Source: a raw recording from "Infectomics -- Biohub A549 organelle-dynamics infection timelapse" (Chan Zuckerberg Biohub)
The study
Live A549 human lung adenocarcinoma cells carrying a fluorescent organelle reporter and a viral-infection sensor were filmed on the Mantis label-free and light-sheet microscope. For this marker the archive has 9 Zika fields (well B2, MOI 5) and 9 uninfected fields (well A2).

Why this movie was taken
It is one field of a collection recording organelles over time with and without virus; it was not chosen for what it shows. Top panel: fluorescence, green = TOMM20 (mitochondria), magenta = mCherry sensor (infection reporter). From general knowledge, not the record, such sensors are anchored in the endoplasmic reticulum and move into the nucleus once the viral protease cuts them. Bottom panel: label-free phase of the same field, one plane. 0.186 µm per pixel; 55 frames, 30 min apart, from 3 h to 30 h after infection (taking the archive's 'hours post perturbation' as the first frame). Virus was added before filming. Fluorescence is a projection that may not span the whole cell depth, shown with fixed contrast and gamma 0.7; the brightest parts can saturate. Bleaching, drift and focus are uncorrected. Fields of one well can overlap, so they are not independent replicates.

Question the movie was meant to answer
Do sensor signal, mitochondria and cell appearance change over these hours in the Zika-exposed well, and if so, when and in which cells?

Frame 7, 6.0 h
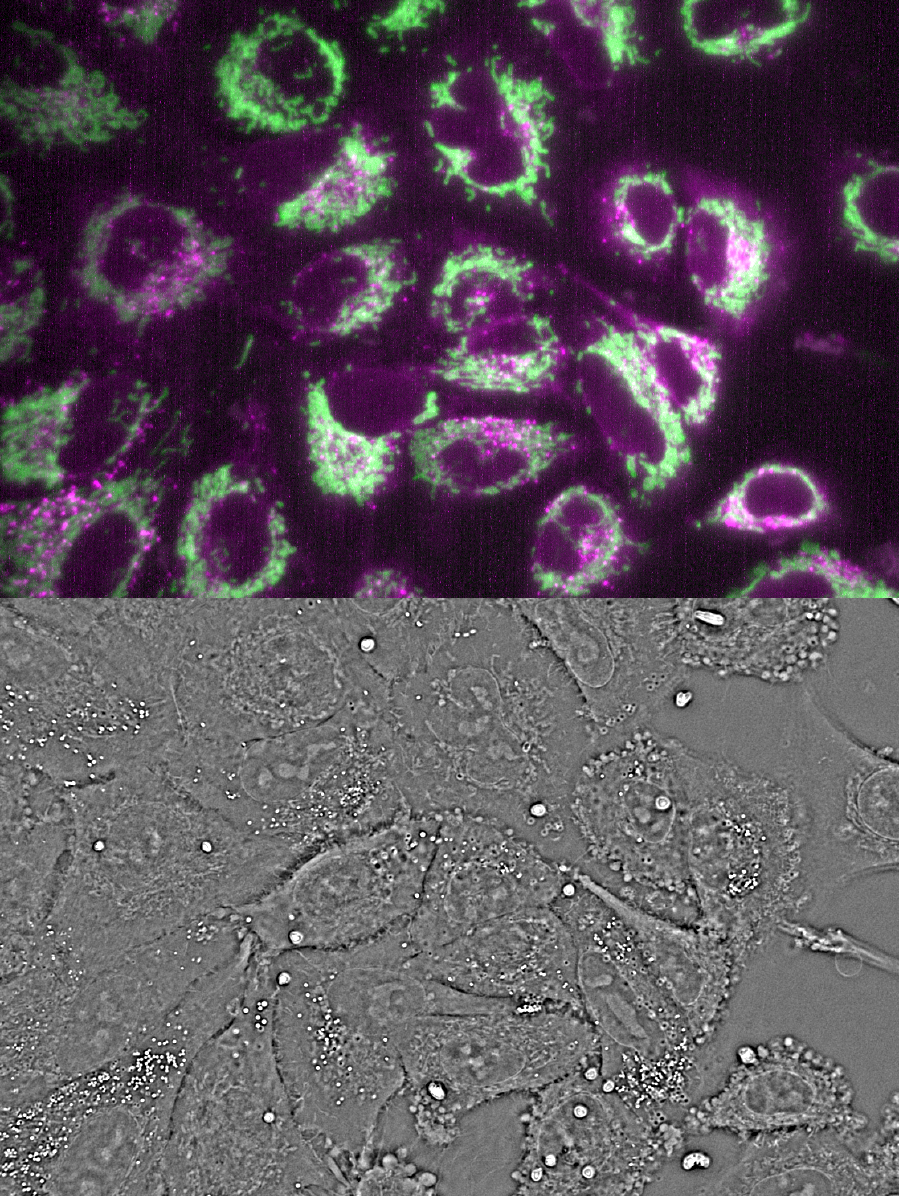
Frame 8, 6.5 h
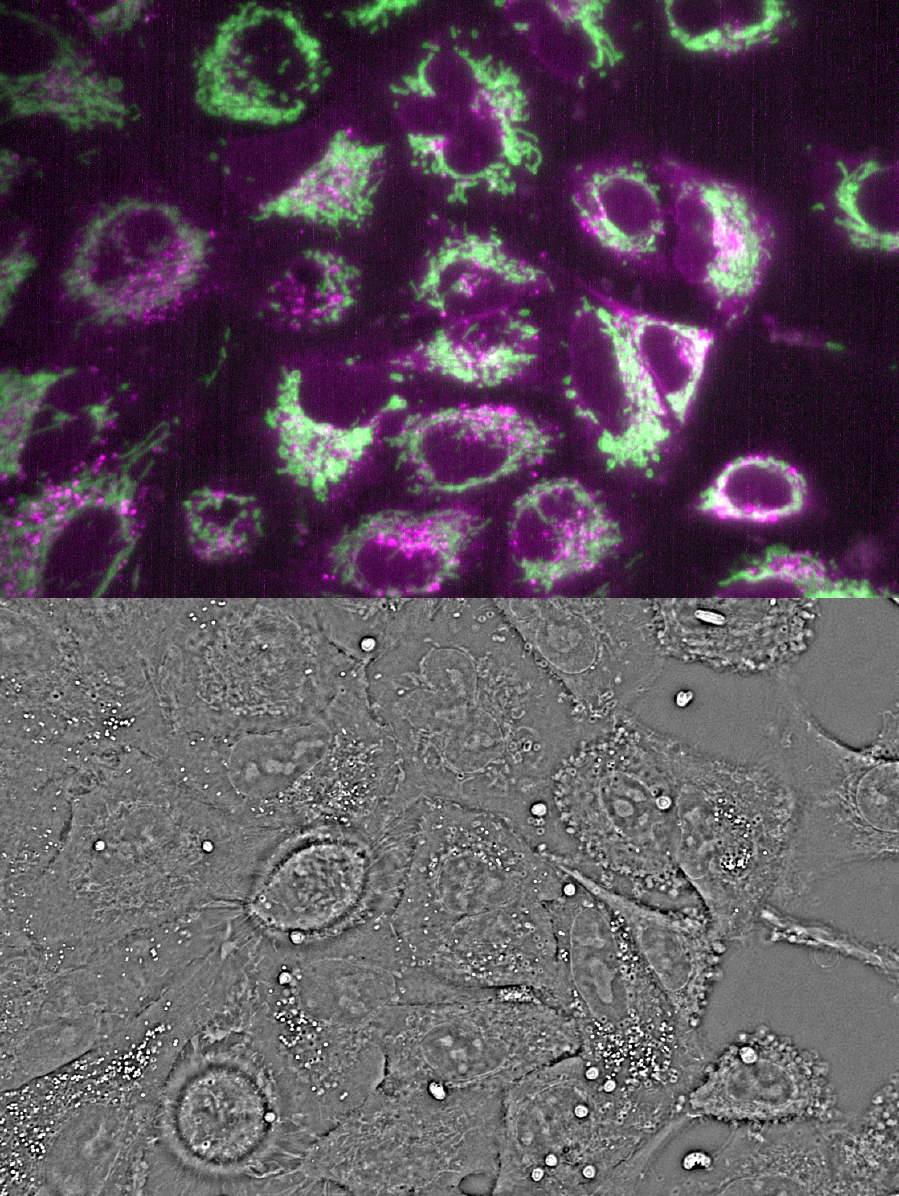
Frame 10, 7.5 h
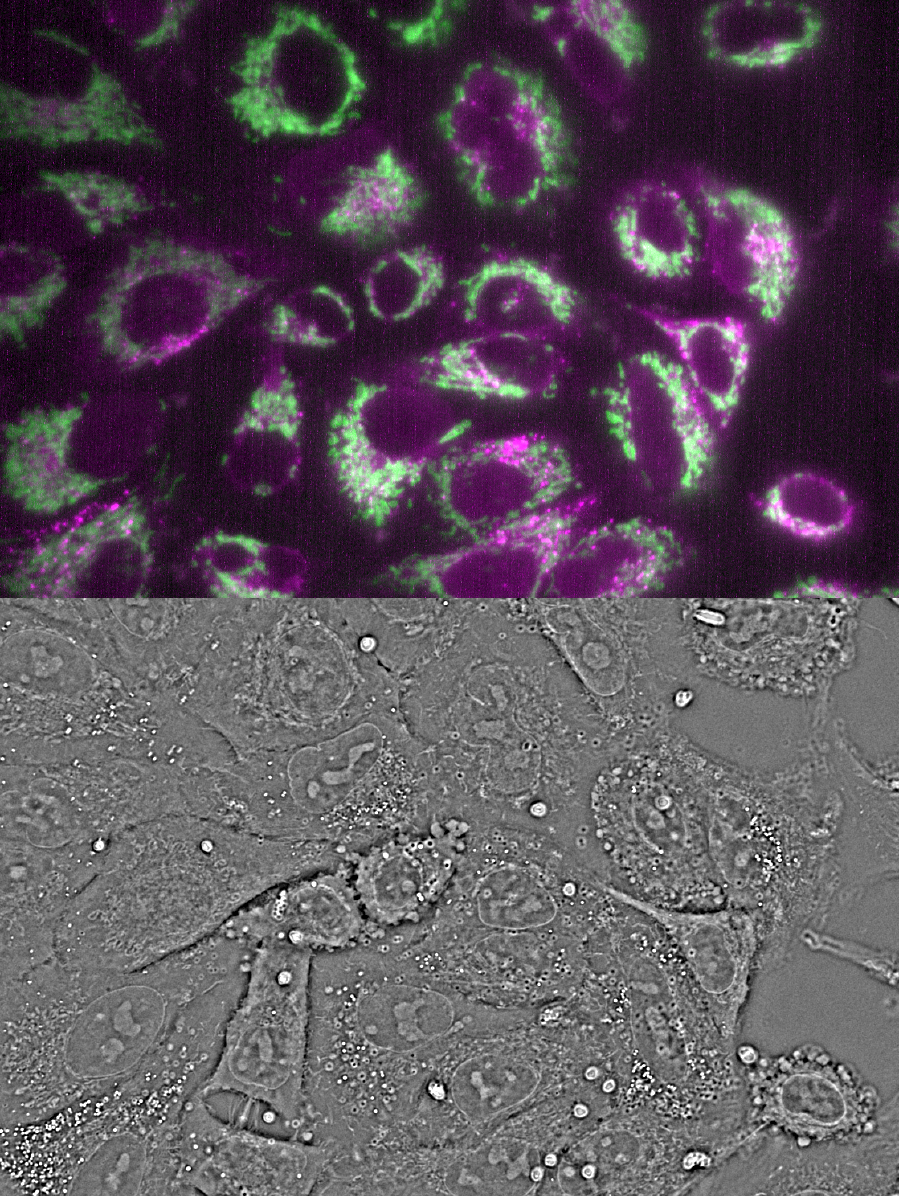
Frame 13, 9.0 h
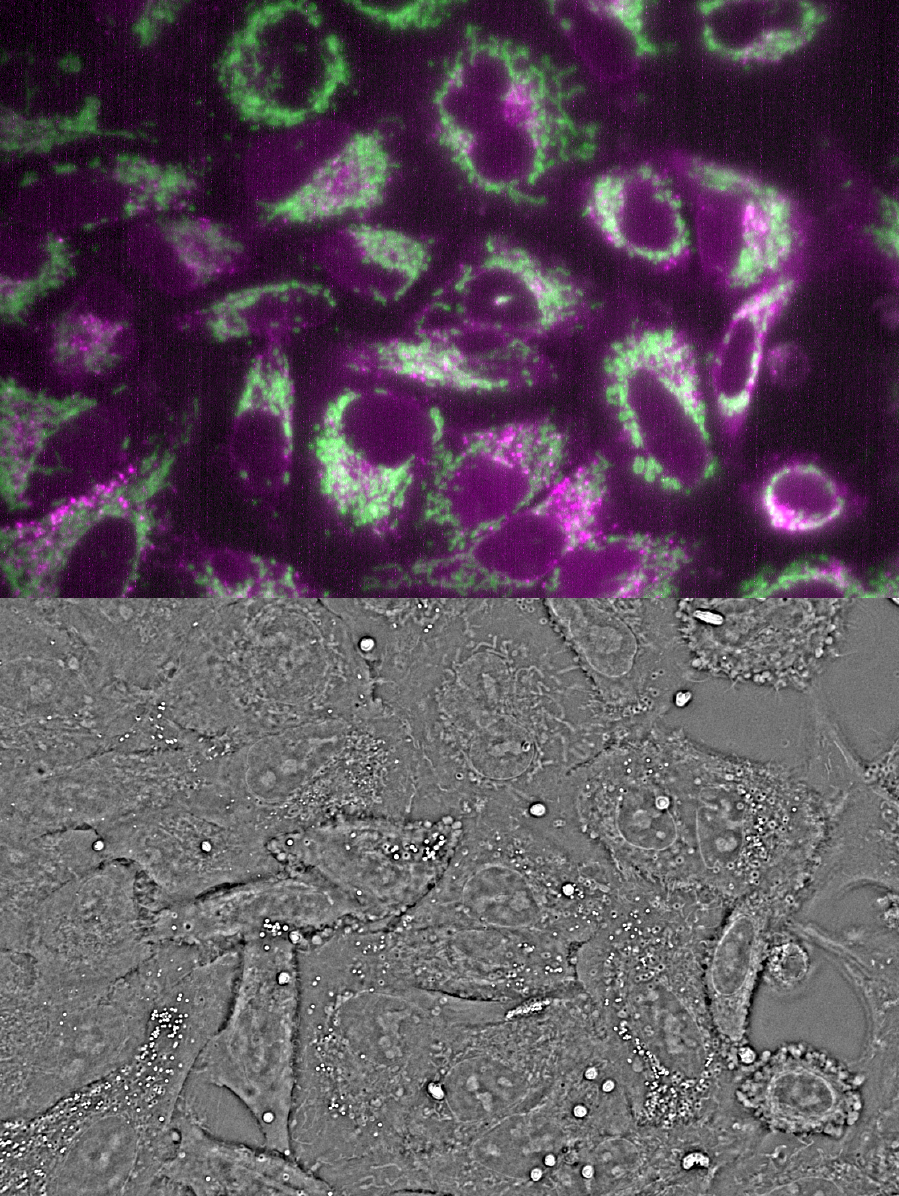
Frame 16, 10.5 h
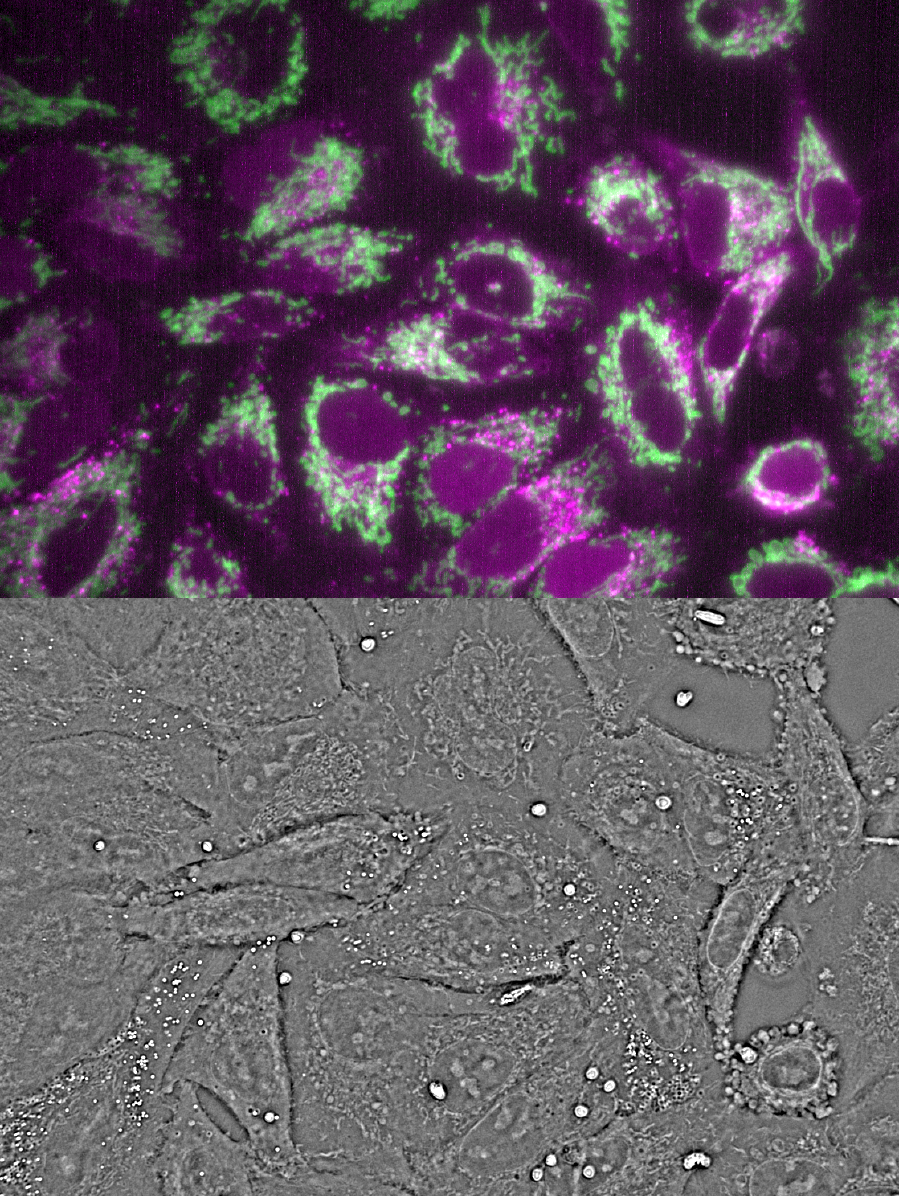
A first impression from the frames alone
A TOMM20-positive body stays within the nuclear outline for about 24 h after division. Seen: soon after the 5 h division, TOMM20-positive material with some mCherry lies inside the nuclear outline. It condenses to a spot, opens into a curl near 11.5-12.5 h, becomes compact again and is still near the nuclear centre at 30 h. Perinuclear mitochondria are remodelled every half hour, so a body that keeps its place in a moving nucleus behaves as if trapped. The sister may show a fainter spot near 17.5-18 h. Inference: mitochondria and ER may have been enclosed when the envelope re-formed, or may sit in a deep nuclear channel. The nucleus stays dark in mCherry and the cell survives, so neither viral protease signal nor damage explains it.

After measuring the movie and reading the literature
Mitochondrial speck held mid-nucleus for 22 hours
In one daughter cell after one division, a speck of mitochondrial material stayed near the middle of the nuclear outline, between nucleoli, for about 22 hours while the nucleus moved around; it may sit in a cytoplasm-filled channel through the nucleus, but this could not be tested without the three-dimensional data.

First, what is missing: no z-stack, lamin or DNA label was available, so whether the body is inside the nucleus, in a channel, or in a surface fold is untested. The case is one nucleus.

What is seen holds. A cell divides at 4.5-5 h. In the upper daughter, mitochondrial and sensor-positive material over the re-forming nucleus becomes a discrete central body by 7-7.5 h and is there at 30 h. From 8.5 h it stays a median 0.76 µm, at most 1.5 µm, from the nuclear centroid while the nucleus wanders about 10 by 8 µm. The outline was seeded from the body, which favours centring, but its place between nucleoli is visible without segmentation.

Could projection create it? Projection could place a mitochondrion from above or below within the outline, and does so commonly for minutes to hours elsewhere. It would not by itself hold it there for 22 h. The single-plane phase image helps: a bright granule lies between sharp nucleoli, above the 95th percentile of random nuclear places in 39 of 44 frames. In f14, 15, 17, 18 and 43 it is not, and bright nucleoli nearby may inflate the score. Mid-nuclear depth is therefore favoured, not shown. No averaging was applied, and tracking was over consecutive frames.

At 11.5-12.5 h a TOMM20 strand joins the body towards the lower nuclear edge; otherwise bridging is mostly near zero. This may be passage through an opening, or an overlap above the nucleus. The presumed ER-anchored sensor is enriched at the body but falls several-fold relative to the cytoplasm. My inference is a membrane-lined channel holding a mitochondrial piece; a fold or sealed inclusion remains possible.

A viral cause is unlikely: the nucleus stays sensor-dark, and 1 of 5 other movies, an uninfected one, has a weaker possible counterpart after division, clear for about two hours. None of 5 has a body of comparable duration, but my screen fragments even the known one, so I claim no frequency.

The record has no paper and does not mention this. The nearest opened work, a nucleoplasmic reticulum review, describes vertical, ER-containing, often nucleolus-associated invaginations that are stable in interphase and may arise at nuclear reassembly. Toroidal nuclei enclosing cytosol and intranuclear mitochondria by electron microscopy are also known. What is left is a single live record, from just after division, of a mitochondrial body keeping its place for about 22 h. It is an example of a probable known kind, not a new process.

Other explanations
1. Mitochondria in a dimple or fold above or below the nucleus (about 20%). For: projection, mitochondria over nuclei are common, and weak phase at f14-18. Against: those seen elsewhere move or vanish in a few frames; this stays central for about 22 h with a phase granule in the nucleolar plane in 39 of 44 frames.
2. Enclosed mitochondrion/ER fragment in the nucleoplasm (about 15%). For: fixed position, long life, mostly no visible link to the rim. Against: strand at f18-20, if it is truly joined.
3. Non-mitochondrial granule, such as lysosome, autofluorescence or bleed-through (about 5%). For: both channels positive (frame-to-frame correlation 0.45), compact late shape. Against: early branched shape like nearby mitochondria; other mCherry puncta are not equally green.
4. Zika effect (<3%, overlapping with the above). Against: nucleus mCherry-dark to 30 h; a possible brief counterpart in the uninfected well. Not a formal test, with one case each.

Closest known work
Nearest opened: PMC9243388 (passages), review of the nucleoplasmic reticulum. Same: ER-containing, mainly vertical invaginations, partly near nucleoli, stable in interphase by live lamin imaging, proposed origin at reassembly; cites Lui 2003 on HeLa nuclear tubules 'with the involvement of mitochondria' (title only). Left as new: one TOMM20 body followed live from just after division for about 22 h; no such record in the passages read.
PMC10822581 (opened in passages): toroidal nuclei with a hole 'encompassing cytosolic components', detected in 80% of screened cell lines. Differs: fixed DAPI images.
PMC7140638 (opened in passages): EM of mitochondria in about 1% of cardiomyocyte nuclei lacking part of the envelope; discusses faulty mitosis but argues against it there. Differs: static, post-mitotic tissue.
PMC6286407 and PMC7773337 (not opened, abstract openings only): envelope reformation and membrane removal from chromatin; related mechanism only.

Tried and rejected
- First spot detector: known body is the longest track of six movies (37 detections), but the other displayed tracks were almost all perinuclear; only the longest were viewed.
- Strict enclosed-spot detector: missed the known body; its empty result is discarded.
- Relaxed version: known body longest (17 frames plus short fragment), next longest 8 frames in an uninfected movie.
- First segmentation leaked in many frames; replaced by a radial outline, which is biased towards the body.
- Trackers slipped to rim mitochondria early in the main movie and outside about f46-48 of the control case; not used.
- Intensity changes are not taken as exchange, since focus and bleaching also change.
- z-stack, lamin and exchange tests could not be run.

